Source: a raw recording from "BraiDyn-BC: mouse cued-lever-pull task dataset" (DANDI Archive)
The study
The database links wide-field calcium imaging of mouse neocortex to behaviour over 15 sessions of learning to pull a lever for water after a tone. The same mice were also imaged at rest and, after training, under anaesthesia during sensory stimulation.

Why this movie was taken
It belongs to the sensory-stimulation sessions. Female mouse VG1-GC#109 (VGluT1-Cre::Ai162, 138 days old) is head-fixed and anaesthetised; GCaMP6s in excitatory neurons is imaged through the intact skull and reports population calcium activity, not single cells. Olfactory bulbs at top, visual cortex at bottom, left hemisphere on the left. Left panel: blue-excited fluorescence, fixed contrast. Right panel: blue dF/F minus violet dF/F (reduces blood-flow signals; some remain on vessels), against each pixel's 25th percentile in this clip, -4.4% (black) to +24.2% (white). Motion-corrected by the authors. Clip 0 to 59.4 s, 199 frames about 0.3 s apart, each averaging 9 raw frames, so faster changes are blurred. Stimuli: right whisker pad 3.9-4.9 and 32.8-33.8 s; flashing light to left eye 14.5-15.5 and 43.1-44.1 s; white noise 24.5-25.5 and 53.3-54.3 s. Spatial scale not recorded; no behavioural video.

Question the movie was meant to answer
Does activity across the dorsal cortex change with each kind of stimulus, and if so where and when, and what happens between stimuli?

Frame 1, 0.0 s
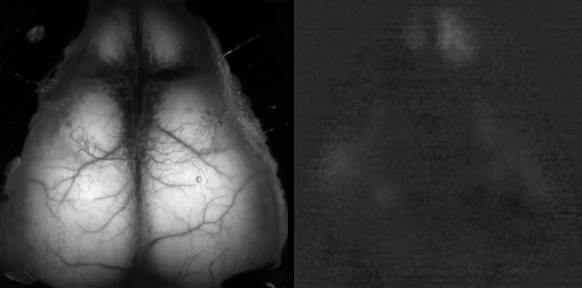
The dorsal neocortex of an anaesthetised mouse lies under intact skull, its two hemispheres flanking the dark midline sinus and the olfactory bulbs in front. Excitatory neurons carry GCaMP6s, which brightens as calcium enters during spiking and synaptic drive, so each spot reports pooled activity of many cells and their processes, with surface vessels showing as dark absorbing branches. Whisker, visual and auditory signals normally reach cortex through the thalamus. Whisker and visual pathways largely cross, so the right whisker pad should engage left barrel cortex and the left eye right visual cortex. Sound should reach auditory cortex on both sides, though that lies far lateral, at the edge of this view. Anaesthesia often leaves primary sensory responses intact while adding spontaneous slow waves, so evoked events must be told apart from these.

No stimulus has yet been given, and most of the cortex sits near its low-activity baseline. Only faint elevations appear in left lateral, probably somatosensory, cortex, in a small spot behind and medial to it, and more weakly along the right hemisphere; they may be weak ongoing activity. The olfactory bulbs are clearly more active, the right more than the left, perhaps from breathing-driven input to mitral and tufted cells.

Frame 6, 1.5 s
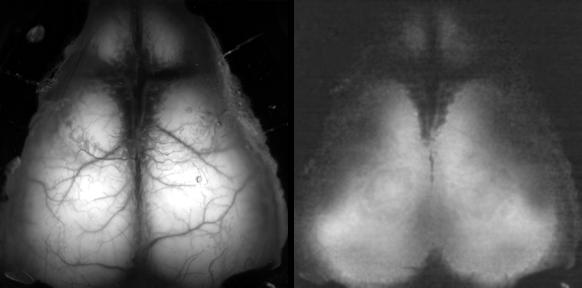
The cortex generates a spontaneous wave of excitation across both hemispheres, more than two seconds before the first whisker stimulus. Excitatory neurons in frontal and lateral, probably motor and somatosensory, cortex become active first, at 0.3 s. Activity fills much of the dorsal cortex by 0.6 s and reaches posterolateral cortex by 0.9 s, while a lateral patch, clearest on the right, stays low. By 1.5 s the anterolateral areas have dimmed, while the medial strip and posterior cortex, including visual areas, have climbed to about 11-17%, so the active zone has travelled backward and inward rather than simply brightening everywhere.

This resembles the slow waves known under anaesthesia, in which recurrent excitation carries cells into a depolarised "up" state before they fall silent. Callosal or shared thalamic input probably keeps the hemispheres nearly synchronous. The faint lateral elevations at 0.0 s now look like this wave's onset. The olfactory bulbs do not follow the cortical rise together: the right weakens while the left strengthens until the two are about equal.

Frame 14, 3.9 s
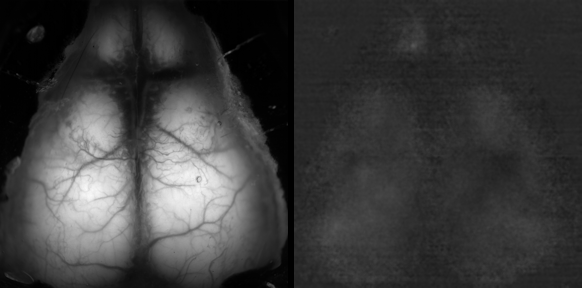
The spontaneous wave peaks once more and then dies out, leaving the cortex quiet just as the first whisker stimulus begins. At 1.8 s the excitatory neurons in posterolateral cortex brighten further on both sides, to about 22%. Frontal and anterolateral areas that had dimmed also re-light, peaking at 2.1 s, which suggests a second surge rather than one clean front-to-back sweep.

From 2.1-2.4 s both hemispheres fade together, with posterolateral cortex and a right lateral strip lingering, and by 3.6 s nearly all cortex is near baseline. Frontal areas alone flicker up briefly at 3.3 s without spreading. Such a widespread decline fits an "up" state ending, probably as adaptation and inhibition stop recurrent firing. GCaMP6s calcium signals decay slowly, so spiking may have ceased well before the glow did.

The left olfactory bulb keeps a small active spot while the right fades, reversing their initial order. At 3.9 s left barrel cortex shows no distinct response yet.

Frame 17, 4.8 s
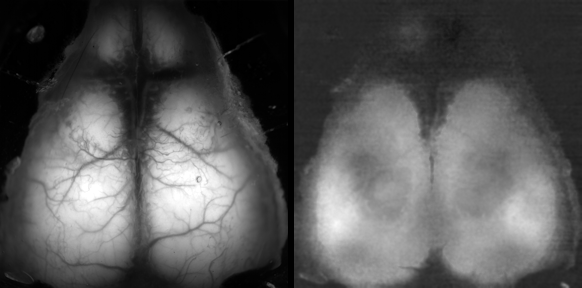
Excitatory neurons across both hemispheres enter a second, stronger wave of activity during the right-whisker stimulus. At 4.2 s, the first frame after its onset, the whole dorsal cortex has already risen, with a left posterolateral focus slightly ahead. That focus and its right counterpart then climb steeply, the left staying stronger. The earlier wave began frontally, so this different starting pattern, with its timing, suggests that whisker input triggered it, though a spontaneous up state arriving by chance remains possible.

The left bias fits crossed whisker input, but the foci probably straddle posterior barrel and neighbouring auditory or association cortex, and they are bilateral. Thalamic input may have ignited recurrent and callosal excitation that spread within one frame interval; sound from the stimulator could also contribute. More medial, probably somatosensory, territory rises less on both sides, enclosing a slightly more active island on the left. The olfactory bulbs do not join in, so this surge is largely neocortical.

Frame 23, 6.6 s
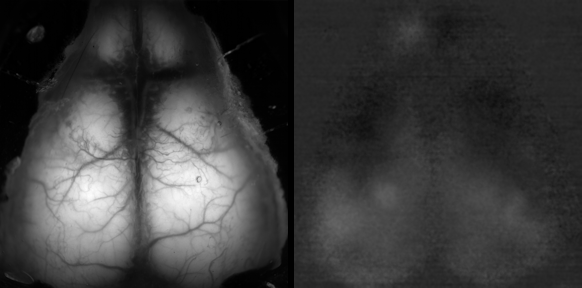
The whisker-period wave peaks at 5.1 s, about when the stimulus ends, and then collapses. Excitatory neurons in both posterolateral foci are most active then, the left still stronger, and all cortex fades from 5.4 s. Frontal and anterolateral areas empty first, while posterior cortex and the two foci linger. By 6.6 s little remains. This decay takes about as long as that of the spontaneous wave, so the cortex may be ending an up state by its own adaptation and inhibition rather than simply following stimulus offset; the timing cannot separate these.

Anterolateral cortex now lies below its baseline, consistent with a silent down state, though leftover blood-volume signal could contribute. The small island in left medial, probably posterior somatosensory or parietal, cortex outlasts its surroundings. It appears near where a spot stood at 0.0 s, so it is probably a recurrent local hotspot rather than whisker-specific. The left olfactory bulb keeps its own weak activity.

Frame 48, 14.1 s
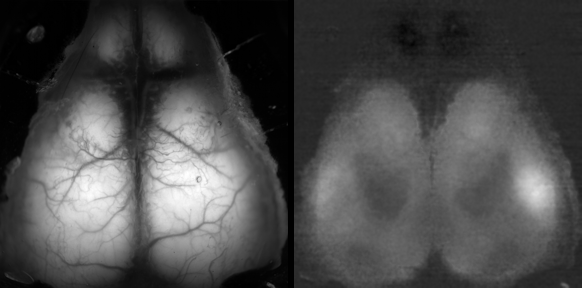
With no stimulus on, the cortex alternates between widespread excitation and silence. Spontaneous waves engage both hemispheres at 9.0 and 14.1 s, separated by a long trough below baseline from about 11.1 to 13.2 s, as in anaesthetic up and down states. The second wave starts in anterolateral cortex at 13.5 s, a second before the light flash, so it is not a visual response, though the flash will arrive on an already active cortex.

Both waves recruit lateral foci on each side and leave medial, probably somatosensory, territory less active, so neither feature is specific to whisker input. Between them, at 10.5-11.4 s, excitatory neurons in right anterolateral and lateral cortex flare while the left rises only briefly and weakly, and the event dies without spreading. Coupling through callosum or thalamus can therefore fail to recruit the whole cortex. The same right lateral area becomes the strongest focus at 14.1 s (about 19%, left 11%), so side bias varies spontaneously.

Faint, paired medial spots at 7.8 s support a recurrent hotspot, now bilateral. The olfactory bulbs drop below baseline, right before left, independently of the cortical waves.

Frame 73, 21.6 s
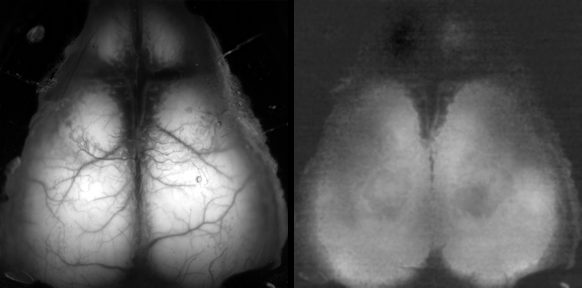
Right visual cortex probably answers the left-eye flash, but only locally, because the light arrives as a spontaneous wave is peaking (14.4-14.7 s). As the rest of the cortex dims, excitatory neurons in a small right posterior patch stand out from 15.0 s, and by 15.9 s remain near 5% while the matching left site is near 1%, as the largely crossed retinal pathway through the thalamus would predict. The patch persists at 16.5 s amid near-silence. A cortex already in an up state may be refractory, so the response stays confined; in other mice in a slow-wave state, stimuli soon after a spontaneous wave often fail to trigger another [PMC9722264]. The large right lateral focus predates the flash, so it is not visual.

Widespread up states return, peaking at 18.0 and 21.6 s. Both begin in paired anterolateral bands (16.8-17.1 and 20.4-20.7 s) and then move to medial and posterior cortex, and the anterolateral areas that fired first are below baseline by 19.2 s. In the first, the right visual patch also re-lights ahead of the left. Both waves invade much of the previously spared medial territory. Posterior spots linger on both sides at 19.2 and 20.4 s, so visual cortex can stay active without light. The right olfactory bulb recovers above baseline while the left stays depressed.

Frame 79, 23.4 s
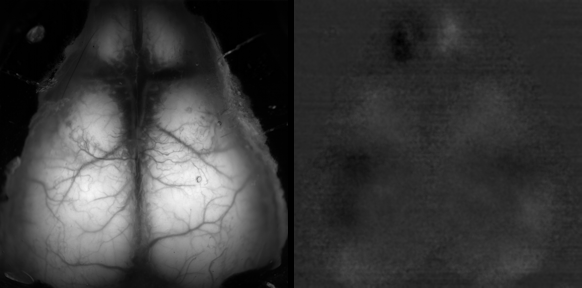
The widespread up state ends, leaving the cortex mostly silent about a second before the first white-noise stimulus. Excitatory neurons stay strongly active through 21.9 s, though anterolateral areas are already weakening, and both hemispheres then fade together from 22.2 s. Anterolateral, probably somatosensory, cortex reaches or drops just below baseline by 22.5 s while medial and posterior areas are still above it. This order repeats earlier waves. Because this wave also began anterolaterally, those circuits may fall silent first simply because they fired first, with adaptation or inhibition following the wave; residual blood signal could deepen the trough. The left medial hotspot again outlasts its surroundings, showing at 22.5 s inside a less active zone.

At 23.1 s, faint paired frontal, probably motor, patches rise while left lateral cortex stays depressed. They weaken slightly by 23.4 s, so this may be a small local up state rather than a new global wave. A weak right lateral focus and posterior spots also persist. The right olfactory bulb stays active and the left depressed, still uncoupled from cortex.

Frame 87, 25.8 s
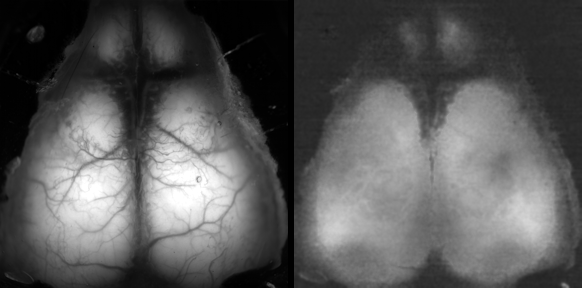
The cortex launches another global up state that overlaps the white noise, but its first local activity precedes the sound. The faint frontal patches fade by 23.7 s, then paired frontal-anterolateral areas and a right medial spot rise again from 24.0 s and more clearly at 24.3 s, before onset at 24.5 s. By 24.6 s they are stronger and the left medial spot has joined. The steep global rise, spreading medially and backward, comes at 24.9 s, about 0.4 s after sound onset. A local flare can die without spreading, so the sound may have helped turn this one into a wave, though recurrent and callosal spread alone could do so.

Posterolateral cortex, nearest auditory areas, is still low at 24.9 s, especially on the left. It then climbs to become the most active region on both sides by 25.8 s. Auditory input usually reaches cortex within tens of milliseconds, so this late recruitment argues against a wave led from auditory cortex. The medial hotspots are not just a wave-ending feature: here they activate early. Both olfactory bulbs brighten alongside, the left returning above baseline.

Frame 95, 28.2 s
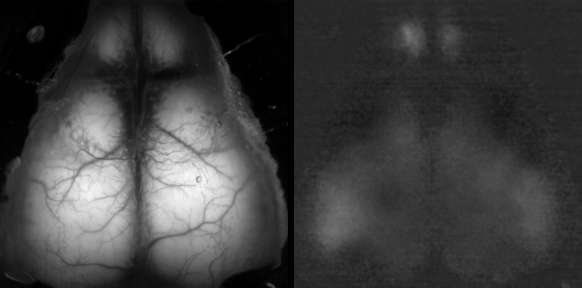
The cortex continues its climb after the white noise has ended, driving the posterolateral foci to their most intense activity, and then falls back toward silence. Excitatory neurons there brighten sharply on both sides by 26.1 s and saturate the display on both sides at 26.4-26.7 s, about 1 s after sound offset, with no dip since the rise began, so this is one sustained build-up rather than a separate surge. GCaMP6s lags spiking, but probably not by that much, so sustained recurrent firing is likelier than a direct sound response. The wave at 1.8 s also ended with a late posterolateral peak without a stimulus, though sound or its offset could have added drive.

Paired medial frontal, probably secondary motor, patches rise and fade with the foci, while the territory between them stays moderate and posterior visual cortex dips. Long-range corticocortical connections known to link sensory and motor areas could couple them, as could shared thalamic input.

All regions dim from 27.0 s. By 28.2 s anterolateral cortex is near baseline while the foci linger, the left stronger. Meanwhile the left olfactory bulb overtakes the right, and both stay bright for a time as the cortex fades.

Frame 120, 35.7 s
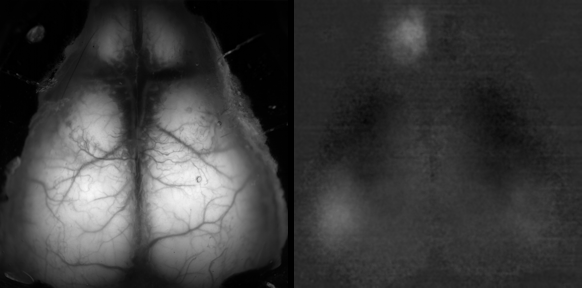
The cortex produces two global up states, the second probably triggered by the whisker stimulus. At 29.4 s, with no stimulus, excitatory neurons in the right posterolateral focus and a band toward medial frontal cortex fire while the left is still silent. The left joins at 29.7 s and the bilateral wave peaks at 30.3 s, subsiding by 31.8 s. The hemispheres are thus not strictly synchronous: one can lead by one or two frames, with callosal or thalamic coupling probably recruiting the other.

Paired anterolateral bands then flare at 32.4 s, before the stimulus, and have begun to weaken at 32.7 s. At 33.0 s, about 0.2 s after whisker onset, new activity appears in the lateral and posterolateral foci on both sides, and by 33.3 s both hemispheres are active around oval, probably somatosensory, islands that remain low, the left lower. These largely fill in by 34.2 s, as the posterolateral foci peak, the left stronger. Late filling suggests spread from surrounding cortex or release from local inhibition. The layout and timing closely repeat the first whisker trial, which favours a whisker trigger, although the earlier bands show that the cortex was already becoming excitable.

At 35.7 s anterolateral cortex falls below baseline and the left focus lingers. Only the left olfactory bulb stays active throughout.

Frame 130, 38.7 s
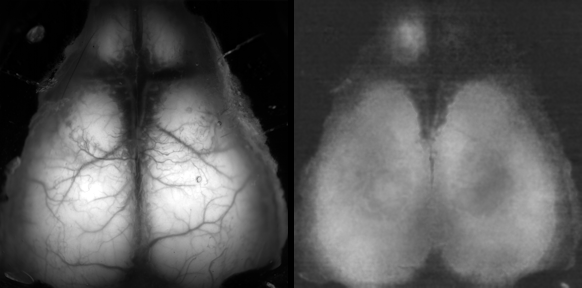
With no stimulus on, the cortex produces two different spontaneous events, a local one that fails to spread and then a global up state. At 36.3-36.6 s, excitatory neurons in paired anterolateral, probably somatosensory and motor, bands fire out of their deep trough, while medial and posterior cortex stay silent. The bands collapse by 37.2 s.

As they collapse, a new wave starts elsewhere: a weak right posterolateral spot appears at 37.2 s, strengthens at 37.5 s and is joined by the medial strip, the right side leading. By 37.8 s activity occupies the medial strip and posterior cortex, including visual areas, on both sides. It strengthens and spreads outward by 38.1 s, and by 38.7 s has invaded the anterolateral areas and posterolateral cortex. This roughly reverses the first wave's route, so no fixed frontal site starts these waves. The anterolateral circuits had just fired, so lingering adaptation or inhibition probably delayed their recruitment.

The left medial hotspot is visible by 38.1 s within less active territory, while the right somatosensory island remains among the lowest areas at 38.7 s. The left olfactory bulb stays active throughout, independent of both events.

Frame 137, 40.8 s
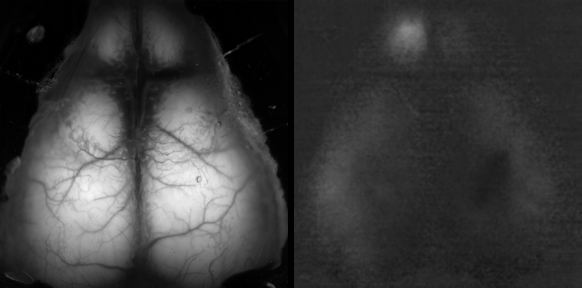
The spontaneous up state finishes its outward journey and then shuts down, still more than two seconds before the second flash. Excitatory neurons in lateral and posterolateral cortex become the most active on both sides at 39.0-39.3 s, while the medial and posterior areas that fired first are already dimming. Activity collapses between 39.6 and 40.2 s, and the posterolateral foci are the last to fade, the left stronger. Early-recruited circuits thus largely fall silent first, probably as adaptation and inhibition follow the wave. Anterolateral cortex, recruited late here, does not empty ahead of posterior cortex, which fits silence following the order of firing rather than a fixed regional difference.

The right somatosensory island stays low throughout and drops below baseline by 40.8 s, though residual blood signal could contribute. The left medial hotspot fades with its surroundings this time. At 40.8 s the right anterolateral band rises faintly, perhaps the start of another event. The left olfactory bulb stays active regardless.

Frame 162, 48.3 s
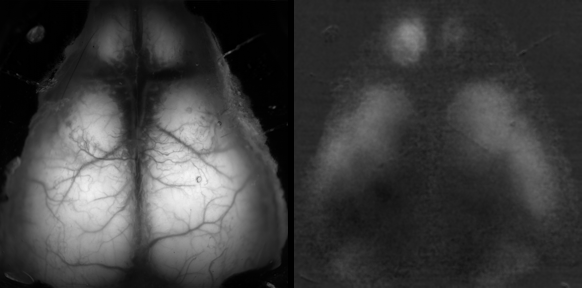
The second left-eye flash very probably triggers a visually led up state from a silent cortex. Paired anterolateral bands flare weakly at 41.1 s and again at 42.9 s without spreading, while most other cortex sits deep below baseline. At 43.5 s, about 0.4 s after flash onset, excitatory neurons in right posterior, largely visual, cortex rise first, by about 4% against 1% on the left. By 43.8 s the right reaches 6% and the left 2%, with the medial strip joining, and by 44.4 s posterior cortex is strongly active on both sides. This right lead is what the largely crossed retinal pathway predicts. The first flash met a wave at its peak, so a rested cortex may explain why this response spread. The 37.8 s spontaneous wave reached a similar layout, so chance is not excluded, but it began from a posterolateral spot. Callosal spread, or light reaching the other eye, could explain the later bilaterality.

By 45.3 s activity has shifted to anterolateral cortex, while posterior patches stay bright, the right stronger, and the left brightens again at 46.2 s. They still linger amid near-silence at 47.1 s, perhaps as reverberation in visual areas. At 48.3 s paired anterolateral bands fire without a stimulus, resembling the 36.3 s event, the right reaching farther back. The left olfactory bulb stays active throughout.

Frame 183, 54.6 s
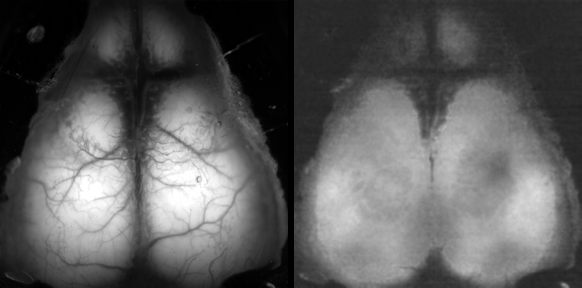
The second white noise probably triggers a global up state from a deeply silent cortex. The anterolateral bands at 48.3 s were first followed by a bilateral wave peaking at 48.9 s, unlike the similar bands at 36.3 s, which collapsed; the same starting pattern can therefore spread or fail. That wave is gone by 50.4 s, and cortex sinks far below baseline, lowest just before the sound and deepest in posterolateral and frontal areas, though residual blood signal may contribute.

At 53.4 s, just after sound onset, excitatory neurons are still mostly silent, with the first small rises in right lateral and frontal cortex. By 53.7 s nearly all the dorsal cortex has risen out of the trough, and by 54.0 s a right lateral focus near auditory cortex is the strongest, the left following. At 54.6 s both hemispheres are strongly active. This timing and lateral start support a sound trigger better than the first trial, where local activity preceded the sound. However, lateral foci also appear in spontaneous waves, and a rebound after long silence could coincide.

The right somatosensory island again lags while the left has largely filled. The left olfactory bulb's long activity fades by 53.4 s, and as the cortical wave rises both bulbs brighten, the right more.

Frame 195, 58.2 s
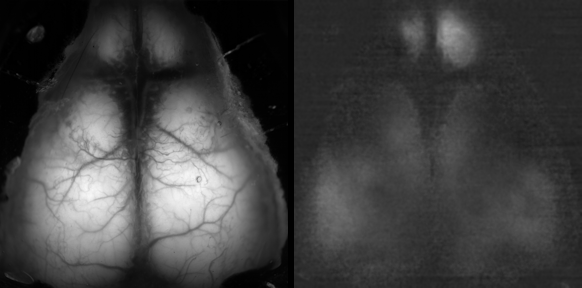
The cortex fires a second global surge after the white-noise wave, then falls back toward silence. Excitatory neurons in the posterolateral foci first peak at 54.9 s, with the right stronger at 55.2 s as anterolateral cortex dims. Activity drops everywhere by 55.8 s without reaching silence, then both hemispheres re-ignite from 56.1 s, about 1.8 s after sound offset. The right focus now sits farther forward and lateral, and the left is strongest at the peak of 56.7 s, so recurrent circuits probably started a fresh up state rather than repeating one response. The first noise trial also reached its lateral peak with paired medial frontal patches after the sound, but so might any long wave; the 1.8 s surge had no stimulus.

The right somatosensory island largely fills by 56.4 s, so it lags rather than staying excluded. All cortex fades from 57.0 s, with the left focus lingering. Both olfactory bulbs strengthen during the first wave, the right more, then hold their level as the cortex rises and falls, and the right is the most active tissue by 58.2 s. The bulbs also brightened together in the first noise trial, so sound, arousal or altered breathing may have reached them, but they do not follow each cortical wave.

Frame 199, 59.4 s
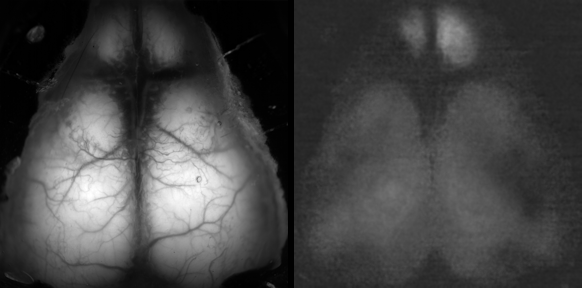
The cortex finishes one up state and almost immediately begins another with no stimulus on, nearly 5 s after the last sound ended. Excitatory neurons fall to near-silence by 58.8 s, with the left posterolateral focus and a left medial frontal spot fading last. By 59.1 s, paired frontal-anterolateral areas and paired medial, probably parietal, patches rise together, the left patch probably being the recurring hotspot. Activity then fills the medial strip and much of posterior cortex by 59.4 s. Separate starting zones on both sides suggest shared thalamic drive or long-range cortical coupling, though spread within one frame interval could look the same.

The right somatosensory island again lags, and the posterolateral foci, which had just been active, join only weakly, perhaps from adaptation. The olfactory bulbs stay active throughout, the right stronger.

Spontaneous waves are frequent in this clip, with global peaks about every 4 s. Both whisker trials, the second flash and the second noise are the best candidates for evoked waves, and the first flash for a local response, but two trials per stimulus in one clip cannot by themselves exclude coincidence.

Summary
Excitatory neurons across this anaesthetised cortex repeatedly switch between shared activity and near-silence, about every 4 s, consistent with up states sustained by recurrent, callosal and thalamic drive and ended by adaptation or inhibition. A spontaneous wave rose frontally at 0.3 s, moved backward and faded by 3.6 s. A second rose 0.3 s into the first whisker stimulus (peak 5.1 s, mostly gone by 6.6 s). Waves without a preceding trigger peaked at 9.0 and 14.4 s, and others at 18.0 and 21.6 s. A wave whose first frontal flare preceded the first noise climbed steadily to a lateral peak at 26.4-26.7 s. Later waves peaked at 30.3 s (spontaneous, right leading by one or two frames), 34.2 s (second whisker stimulus), 39.0 s (spontaneous), 45.0 s (second flash), 48.9 s (spontaneous), and 54.9 and 56.7 s (during and after the second noise); another was building at 59.4 s. Starting sites varied: anterolateral, medial-posterior or posterolateral, and areas that fired first usually fell silent first. Some events stayed local (paired bands at 36.3 s) or mainly right-sided (10.5-11.4 s). The olfactory bulbs followed a slower course, but both brightened during each noise trial.

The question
Largely, with caution. Between stimuli, large, mostly bilateral waves occur without any stimulus (for example 0.3-3.3, 9.0, 30.3, 37.5-39.6 and 48.9 s). Stimuli probably add to these. Both whisker trials were followed within 0.2-0.3 s by waves with nearly the same left-biased lateral and posterolateral layout. The second flash was followed at 43.5 s by a rise led by right visual cortex, which then spread to both sides. The first flash met a wave at its peak and left only a right posterior patch (15.0-16.5 s). The second noise was followed by a bilateral wave with an early right lateral focus (53.4-54.0 s). The first noise met local activity already under way at 24.0-24.3 s and may only have amplified it.

Two trials each cannot exclude coincidence, but three other anaesthetised recordings, one from this mouse, agree. Over all four, 13 of 16 whisker or noise stimuli were followed by a wave onset within about 0.75 s, against roughly 13-24% for random times, and the three failures met a wave already in progress. All eight flashes were followed by more activity in right than left visual cortex. This fits reports that stimuli in a slow-wave state trigger large waves from the stimulated sensory area unless one has just passed [PMC9722264]. Except for the confined first-flash patch, no isolated primary response appears; averaging many trials by time since the last wave would separate the parts.

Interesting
1. Oval medial, probably somatosensory, islands on both sides repeatedly fill late. The lagging side alternates: left lower at 30.0, 33.3 and 45.3 s, right lower at 39.0 and 54.6 s. Local inhibition or weaker recurrent drive could delay them. Moderate confidence in the lag, low in the mechanism; blood signal may remain. Compare the violet channel and record electrically on both sides.

2. The two olfactory bulbs vary over many seconds, mostly independently of each other and of single cortical waves: right stronger at 0.0 s, left at 6.6 and 40.8 s, right again at 59.4 s. Yet both rose together at about 24-26 and 53-55 s, in the two noise trials. Unequal nostril airflow, central modulation or a sound-evoked change in breathing could drive this; the cause is a guess. Record airflow at each nostril through repeated sounds.

3. Similar anterolateral starts collapse (36.3, 41.1 s) or precede a global wave (17.1, 48.3 s). Excitability elsewhere, set by recent firing, may decide whether activity spreads. Moderate confidence in the difference, low in the mechanism. Evoke starts optogenetically at varied delays after a wave, with and without callosal silencing.

